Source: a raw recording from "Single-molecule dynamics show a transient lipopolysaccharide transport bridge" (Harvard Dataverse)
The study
The authors label one subunit (LptA, B, C, D or E) of the machine that carries LPS from the inner to the outer membrane and film single molecules by TIRF, which lights only the side of each cell next to the coverslip. The bacteria are inferred to be live Escherichia coli.

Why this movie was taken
It is one of several recordings with an arabinose-inducible LptC-LptA fusion protein, here induced according to the file name (concentration unknown); uninduced controls exist. Grey is labelled LptB, the cytoplasmic ATPase of the inner-membrane complex (subunit inferred from strain numbers; tag and dye unknown). Frames are 0.50 s apart, 0 to 74.8 s, the start of a 200 s recording; this slow rate is the kind used for spot lifetimes. No stimulus is recorded. The view is a spot-rich 30.7 µm crop, 0.080 µm per pixel, smoothed, background-subtracted, with fixed contrast and no bleach or drift correction. Cell outlines are not shown. Spots can also vanish by bleaching, blinking or leaving the lit zone; some may be dye stuck to the glass. Brightness and spot counts cannot be compared between movies.

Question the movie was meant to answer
How long do LptB spots stay visible in place when the fusion is induced, compared with uninduced cells?

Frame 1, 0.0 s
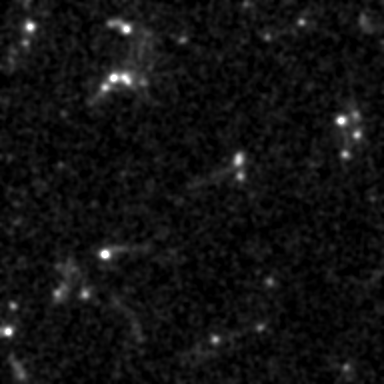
LptB is the ATPase that powers LPS export. In work on purified and cellular Lpt proteins, an LptB dimer sits under LptF and LptG in the inner membrane, and ATP hydrolysis drives LPS extraction and pushes it through LptC onto a periplasmic bridge of LptA, which docks on LptD-LptE in the outer membrane. LptB has no membrane span of its own, so a complex tied into a bridge should be held nearly still, while an unbridged one should wander in the inner membrane and free LptB should move faster still through the cytoplasm.

The experiment asks whether induced LptC-LptA fusion changes how long LptB stays put. The fusion could strengthen the bridge by sparing it one joint, or compete with native LptC and LptA; this frame cannot tell which.

At the outset, LptB appears in two forms. Some molecules give compact spots, alone or in clusters of several within a micrometre or two, as expected if they barely moved during the exposure. Others probably make up the faint bands, roughly 3 to 4 µm long, close to the length of an E. coli cell: moving LptB blurred along the cell, perhaps with some autofluorescence. The brightest spots may hold several labels, and isolated ones may be dye on glass. Persistence must come from later frames.

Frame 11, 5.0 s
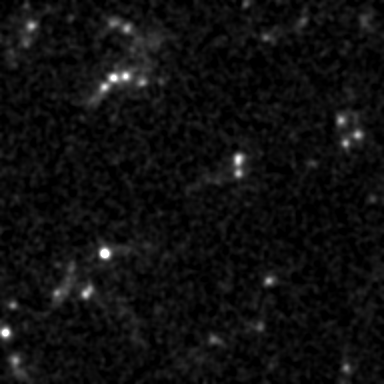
Two LptB behaviours now separate: most compact spots hold position for the whole 5 s, far longer than free diffusion would allow, as expected if many of these complexes are held in bridges. The upper chain and the very bright lone spot barely move, though one of two close LptB at the chain's bend disappears by 4.5 s. Dye on glass would also look still.

In the right-hand cluster, one LptB creeps about 0.9 µm, nearly all of it by 4 s, while two neighbours stay fixed, so the cell itself is not drifting. It is probably an unbridged complex in the inner membrane that is slowing down. Its brightest neighbour drops sharply between 1.0 and 1.5 s but stays visible in place, suggesting one of several labels bleached or left.

At lower left, a band gives way to a compact spot from about 1.5 s, and a second spot joins an existing one about 0.5 µm away by 1.0 s; both could be mobile LptB being captured. Other bands reshape between frames, favouring moving LptB over autofluorescence. One isolated spot fades and returns, so a single disappearance need not mean release.

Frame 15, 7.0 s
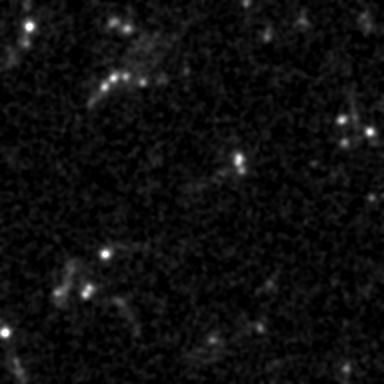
Some LptB now leaves the held state while most of it stays put. In the right-hand cluster, the outermost LptB is compact through 5.5 s and smears into weak signal by 6.0 to 6.5 s. A brighter compact spot appears about 1 µm away at 7.0 s, while its two neighbours keep their places. One complex may have let go, diffused and been recaptured, but bleaching plus arrival of a different LptB fits equally well.

Near the bottom left, a spot gives way to a band by 5.5 s, and the isolated spot at lower right fades to a faint streak at 7.0 s. Both look more like renewed movement than simple bleaching, which would leave no streak unless other mobile LptB supplied it.

In the central pair, the lower LptB creeps about 0.4 µm toward its fixed partner, suggesting slow membrane diffusion. One chain member dims abruptly in place between 6.5 and 7.0 s, probably by losing or bleaching one of several labels.

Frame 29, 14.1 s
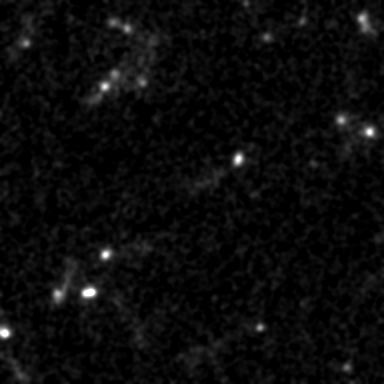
Bound and mobile LptB keep exchanging, with more long-lasting spots lost than gained. In the upper chain, two middle members vanish by 7.5 s while their neighbours stay, and a dim spot returns near one of their sites by 13.1 to 14.1 s: rebinding or dye recovery. The mobile member of the central pair is also gone by 7.5 s, though its fixed partner persists. In the right-hand cluster, the lower LptB, which had stopped creeping, gives way to diffuse signal by 9.5 s, which favours release over bleaching, but doesn't prove it.

Some captures are probably brief: compact spots appear within two bands at lower left at 8.0 s and are absent at 9.5 s. The bright lower-left complex elongates at 12.6 to 13.6 s, as if a second LptB paused beside it. At upper right, signal that has flickered in one small area brightens into a compact spot with a weaker neighbour at 14.1 s, too recent to call a capture.

The close pair at lower left brightens by 8.0 s, dips at 13.1 s and recovers while its axis turns, so at least one partner creeps. The brightest upper-left spot also dims, recovers, then vanishes. Such blinking would make simple disappearance times underestimate true residence.

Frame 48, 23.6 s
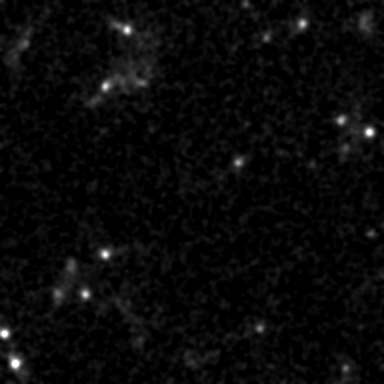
LptB is sorting into long-held complexes and brief captures. Both main spots in the right-hand cluster, and one in the upper chain, keep their places throughout, as expected if they are tied into bridges.

Some held spots lose only part of their signal. The fixed central LptB falls to roughly a third of its brightness between 14.1 and 15.6 s and stays in place, probably because one or more of several labels bleached or left. In the close pair at lower left, the signal halves between 15.6 and 16.1 s, and one partner is gone by about 22 s while the other stays, so neighbouring complexes are lost independently.

Other stops are short. The LptB above that pair becomes brighter and elongated at 17.1 to 19.1 s, then returns to its earlier level: probably a second LptB pausing alongside. At far lower left, LptB is compact at nearly the same place from 15.6 to 17.1 s, around 21 s and again from 22.6 to 23.6 s, with a band between stops, favouring repeated capture.

At upper right, LptB becomes compact again at 17.6 s and blurs by 20.6 s. At the right, a dim LptB seen from about 15 s creeps about 0.5 µm, more like an unbridged membrane complex than dye on glass.

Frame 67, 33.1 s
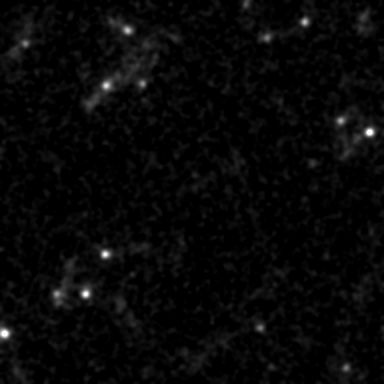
Brief LptB stops now stand out clearly against long-held complexes. At lower left, one LptB keeps its place throughout while another bright stop appears beside it at 25.1 s, about 0.6 µm away, and is gone by 26.1 s. A separate one appears about 1.3 µm away at 31.6 s and is gone by 32.6 s. Resolving two spots strengthens the earlier reading of a second LptB pausing alongside, probably drawn from the mobile pool in the same cell, whose faint band extends that way. The two visits could be one molecule or two.

The central spot, already dim, disappears at about 24 s, and the far-lower-left one by 25.1 s. The central band was there beforehand and does not brighten, so bleaching of a last label explains that loss as well as release does. At far lower left, LptB that repeatedly alternates between a spot and a band is more probably released again.

The two main right-hand complexes and one in the upper chain remain in place, without a clear change in brightness, as bridged LptB should. The slowly creeping LptB at the right is gone by 24.1 s.

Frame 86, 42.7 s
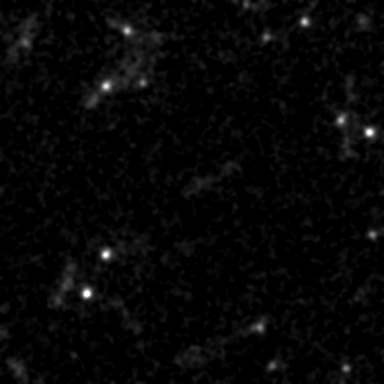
Long-held LptB complexes persist while mobile LptB keeps making short stops. The upper of the two lower-left complexes becomes much brighter and elongated from about 37.7 to 40.2 s, then returns to near its earlier level by 41.2 s. The long axis turns in between, as expected if a second LptB paused beside it and shifted; brightening of one fixed label would not elongate it.

Nearby, a spot that had been compact since the start stays so to 36.1 s and is gone by 36.6 s. The cell-length band around it was there before and does not brighten, so it marks other mobile LptB in that cell and cannot separate release from bleaching. The bright LptB farther left dims from 41.2 s and is gone by 42.2 s with no clear band, equally ambiguous.

At upper right, a stop seen at 39.7 s is gone by 41.2 s. At the right, a spot seen at 36.1 s returns to the same site at 42.7 s, through rebinding or blinking. Near the bottom, a dim spot appears between about 34 and 38 s and then stays put: a new capture, or dye landing on the glass.

Both main right-hand complexes and the upper-chain one still hold. The inner right-hand and chain ones now span nearly 43 s; the outer right-hand one has been in place for about 36 s.

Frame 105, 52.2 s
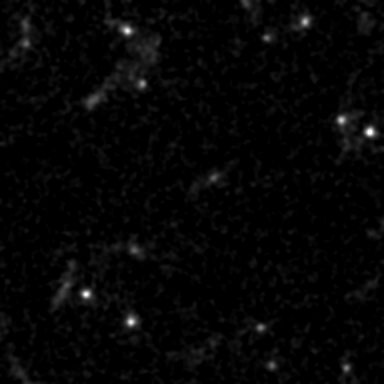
Long-held LptB complexes turn over too. The upper of the two lower-left complexes holds to 46.7 s, is weak at 47.2 s with diffuse signal farther along its cell, and is gone by 47.7 s, leaving a faint band that is no brighter than before. A blurred spot gathers about 2.3 µm away at 52.2 s. Release into the mobile pool followed by slowing could give this sequence, but bleaching plus another LptB fits as well. Its lower neighbour never moves.

Beyond that neighbour, dim LptB shifts about 0.7 µm between 48.7 and 50.7 s, then becomes bright and compact by 51.7 s, probably a capture. A stop also forms within the central band at 51.7 s.

The outer right-hand complex disappears at 45.2 s, stays dark to 47.7 s, and returns to within about 30 nm of the same position, recovering its full brightness by 49.7 s. Blinking is the simplest reading, but rebinding at the same docking site would look alike, so its hold should not be called unbroken. The topmost complex above the chain flickers but stays, while a bright chain member below it vanishes abruptly between 51.2 and 51.7 s, by release or bleaching.

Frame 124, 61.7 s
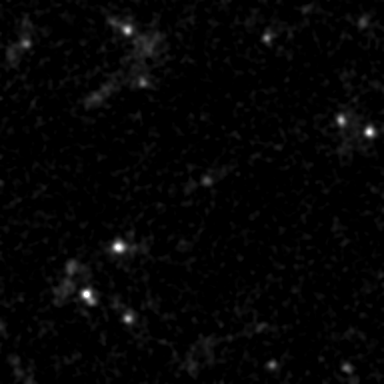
Mobile LptB keeps stopping and moving on beside complexes that stay put. In the lower-left cell whose blurred LptB had begun to gather, a bright stop forms at 52.7 s and gives way to a faint band by 54.2 s. Another forms about 0.6 µm away at 58.7 s and holds to 60.7 s. At 61.2 s it spreads into a faint smear, and at 61.7 s a bright compact spot stands about 0.8 µm along the cell. This looks like release, fast movement and a new stop, although exchange between two molecules is possible.

The fixed complex below elongates from 60.7 s, probably because another LptB pauses about 0.7 µm away. The newly captured LptB beyond it stays bright to 60.2 s, but creeps about 0.3 µm and dims, so its hold is loose or brief.

Several long-held spots are lost. Two at the top and upper right vanish abruptly by 53.7 and 59.2 s without a clear band. One near the bottom, present from the start, dims out at about 57 s just as another LptB stops elsewhere in the overlapping bands for about 3 s; both are visible together at 56.7 s, so the second need not be the first. Both main right-hand complexes hold, and the topmost complex again fades and recovers.

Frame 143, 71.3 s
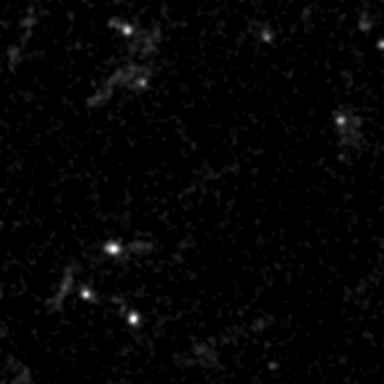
LptB turnover now reaches one of the two long-held right-hand complexes. The outer one is bright to 62.2 s, gone by 63.3 s and still absent at 71.3 s, longer than its earlier blink. Release or bleaching could end it; its inner neighbour stays put. At upper left, a dim LptB held since the start is also lost by 65.8 s.

At lower left, the LptB paused about 0.7 µm from the fixed complex brightens by 62.8 s, stays to 65.8 s and is gone by 66.3 s, so this neighbour's stop lasts about 5 s. The fixed complex keeps its place, so a brief stop and a long hold coexist within micrometres.

The LptB above wanders about 1 µm by 66.3 s, compact in some frames and blurred in others, reaching within 0.2 µm of the site where a complex was held until 46.7 s. It partly returns, fades, then brightens, all near one end of its faint band. It is probably unbridged membrane LptB, possibly more than one molecule. The loosely held LptB shifts another 0.4 µm, brightens by 64.8 s and holds from 66.3 s, consistent with recapture. The central stop at 61.7 s lasts about a second and dissolves into a band, favouring release, since much older spots have not bleached.

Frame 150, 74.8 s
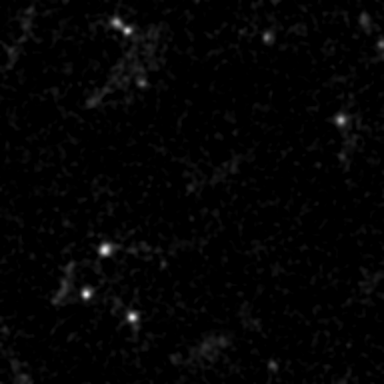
Mobile LptB completes a release-and-stop cycle beside complexes that stay held. In the upper lower-left cell, the wandering LptB is bright at 71.3 s, spreads into two faint patches by 71.8 s and is almost invisible at 73.3 s. Faint signal returns at 73.8 s, then a compact spot forms at 74.3 s and is bright by 74.8 s, about 0.7 µm from the earlier stop and close to the end of the cell. Because the spot spreads before it disappears, release into faster diffusion fits better than bleaching; fast LptB also keeps little of the stopped spot's light within the lit zone. The new stop could be the same molecule or another.

Near the bottom, LptB gathers within a band at 71.8 s, is compact at 72.3 to 72.8 s and disperses by 74.3 s, probably a brief capture. In the topmost pair, diffuse LptB sharpens beside a persistent spot by 74.8 s, through capture or recovery from blinking.

The fixed lower-left and inner right-hand complexes hold. The recaptured LptB has now stayed put since 66.3 s. Whether the fusion lengthens these holds still needs the uninduced cells.

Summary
LptB powers LPS extraction from the inner membrane. A complex joined to the outer membrane by a bridge should stay nearly still, whereas an unbridged one should wander. With the fusion induced, LptB showed both behaviours. Five spots kept their sites from 0 to 74.8 s: the inner right-hand one, the fixed lower-left one, the topmost one (with fades), and two dim ones, at the chain's far end and at upper right. They jittered by only tens of nanometres. The outer right-hand LptB arrived at 7.0 s, went dark from 45.2 to 47.7 s, returned to the same point and was lost by 63.3 s. Other long holds ended at about 36, 42, 47, 51.5, 57 and 65.5 s. Many stops lasted only about 1 to 5 s, as at 25.1, 31.6 and 52.7 s, and some LptB crept while compact. Cell-length bands were usually present before a spot was lost and did not brighten at the losses tested in isolated cells, so they rarely separate release from bleaching. The clearest releases are spots seen spreading first, at 61.2 and 71.8 s. Bridging itself was inferred from stillness, never seen.

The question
Partly. In this induced cell field, LptB visibility in place ranges from about 1 s to at least 74.8 s. The long holds appear at 0, 14.1, 33.1, 61.7 and 74.8 s. The outer right-hand hold lies between 7.0 and 63.3 s, about 56 s with one dark gap, and short stops between 25.1 and 33.1 s. These are visible times, not true residence times: holds already present at 0 s or lasting to 74.8 s are truncated, bleaching shortens them, blinking splits them, and dye on glass could mimic the longest. This movie alone cannot give the comparison. A rough comparison with other recordings of the dataset does not settle it: 26 to 58% of newly appearing spots outlast 5 s in four induced fields, including this lowest one, against 29 and 41% in two uninduced fields. Tolerating longer dark gaps gives 45 to 68% against 40 and 51%. Uninduced fields also contain spots that last all 75 s, so such holds do not require induction. Whether the fusion lengthens, shortens or leaves unchanged LptB's hold remains open here.

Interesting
1. LptB repeatedly paused 0.6 to 1.3 µm or less from a held complex: beside the upper lower-left one around 13, 18, 25, 31.6 and 39 s, and beside the lower one from 60.7 to 65.8 s. Bridges may cluster, or one molecule may keep revisiting. Confidence is low to moderate, since chance encounters in a small cell could do this. Test: compare stop positions with simulated random stops inside cell outlines, and label LptD in a second channel.

2. Some compact LptB moved, by 0.9 µm over the first 4 s at the right-hand cluster and by 0.5 µm between 15 and 23 s at the right. These may be LptB in unbridged membrane complexes, so compactness alone would overcount bridges. Confidence is moderate; molecular exchange is possible. Test: track at faster frame rates, with LptA or LptC depleted.

3. LptB returned to the same sites. At far lower left it stopped within about 0.2 µm of one point from 1.5 to 5, at 8, from 15.6 to 17.1, around 21 and from 22.6 to 24.1 s; at the upper lower-left site it came back within 0.2 to 0.3 µm at 66.3 to 67.3 and 74.8 s. Outer-membrane docking sites may outlast LptB's stay. Confidence is low to moderate, because both sites lie near a cell end, where mobile LptB could be confined by geometry. Test: use two-colour LptB and LptD, with fixed cells as a blinking control.

